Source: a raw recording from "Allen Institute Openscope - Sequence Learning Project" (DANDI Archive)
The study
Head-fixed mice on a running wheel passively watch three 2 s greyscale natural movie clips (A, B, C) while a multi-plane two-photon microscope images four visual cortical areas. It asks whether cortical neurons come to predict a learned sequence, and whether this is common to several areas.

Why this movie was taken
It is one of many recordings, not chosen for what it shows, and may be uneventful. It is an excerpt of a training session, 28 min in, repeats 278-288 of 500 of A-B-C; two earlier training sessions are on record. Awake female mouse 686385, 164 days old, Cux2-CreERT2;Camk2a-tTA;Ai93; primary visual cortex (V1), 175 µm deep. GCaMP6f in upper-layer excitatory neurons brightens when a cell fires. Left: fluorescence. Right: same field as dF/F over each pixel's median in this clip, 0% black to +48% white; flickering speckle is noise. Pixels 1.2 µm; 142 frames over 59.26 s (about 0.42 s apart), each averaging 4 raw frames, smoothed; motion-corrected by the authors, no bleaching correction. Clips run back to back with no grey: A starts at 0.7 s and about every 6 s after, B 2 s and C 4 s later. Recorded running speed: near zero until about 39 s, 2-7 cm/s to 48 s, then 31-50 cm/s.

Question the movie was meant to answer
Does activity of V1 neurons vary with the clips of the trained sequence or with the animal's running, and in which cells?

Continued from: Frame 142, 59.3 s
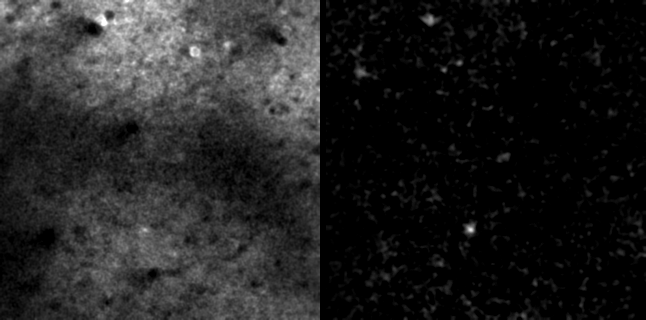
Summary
Layer 2/3 excitatory neurons of V1 fire in sparse, brief bursts. Spikes let in calcium, GCaMP6f brightens, and most bursts fade within about a second. Firing passes between small, scattered groups in an order that repeats every 6 s, already while the mouse is still (0-39 s). Of 26 sources with at least four bursts, 22 cluster at particular clip phases. One upper-field cell fires late in nearly every C, a top-edge source at nearly every C-to-A change, the upper-field cell beside the bright ring neuron early in all ten A clips, and an upper-left soma beside a vessel late in most B clips. Strength varies widely and single responses are skipped.

The neuropil follows the clips too: at rest it is highest mid-B and around the C-to-A change, and dips in A and at the B-to-C change. It runs about 2% above this resting pattern from 39 to 50 s, then returns to it although running is fastest.

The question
Clip phase: yes, clearly, in many cells, at rest and in running. Other work on V1 describes the same style: movie responses as sparse episodes, stable in time but variable in gain across weeks [PMC8397750].

Running: not settled, but membership changes. The shadowed-band cell fires early in A in all eight passes up to 43.3 s and in neither fast-running one. A small source below the band fires early in C in all four running passes and in none of six at rest. Bursts at 49.2 and 58.4 s could include running gain. Running comes only at the end, so time, chance and a slight change of plane are alternatives; the number of active cells had already risen by 31 s, before running. Learning or prediction is untested: there is no untrained order.

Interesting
1. Two upper-field sources about 8 µm apart alternate: the first early in A and early in B, the second late in A and mid- to late B (31.5-34.5, 43.7-46.2, 55.5-58.4 s). Neighbours may receive different inputs, a local mix of tuning. Fairly sure of two cells, less of the cause. Test: separate their signals, average all 500 repeats, and map receptive fields and orientation.

2. The neuropil swing is clip-locked at rest and recurs in two later recordings of this mouse at rest. It probably reflects shared drive to many axons and dendrites; in other work V1 neuropil responses to gratings are more reliable than those of somata [PMC5519560]. Blood-volume effects can mimic such changes, falling at grating onset and rising by about 1% at running onset even with an activity-independent label [PMC12119086]. Sure of the pattern, moderately of neural origin. Test: an activity-independent fluorophore, averages split by running.

3. The shadowed-band cell drops out and the small source below the band joins as running starts or deepens. Running may change which inputs reach threshold. Low to moderate confidence, with about 250 source positions compared by eye or measurement. Test: compare interleaved rest and running repeats, controlling for depth, pupil and eye position.

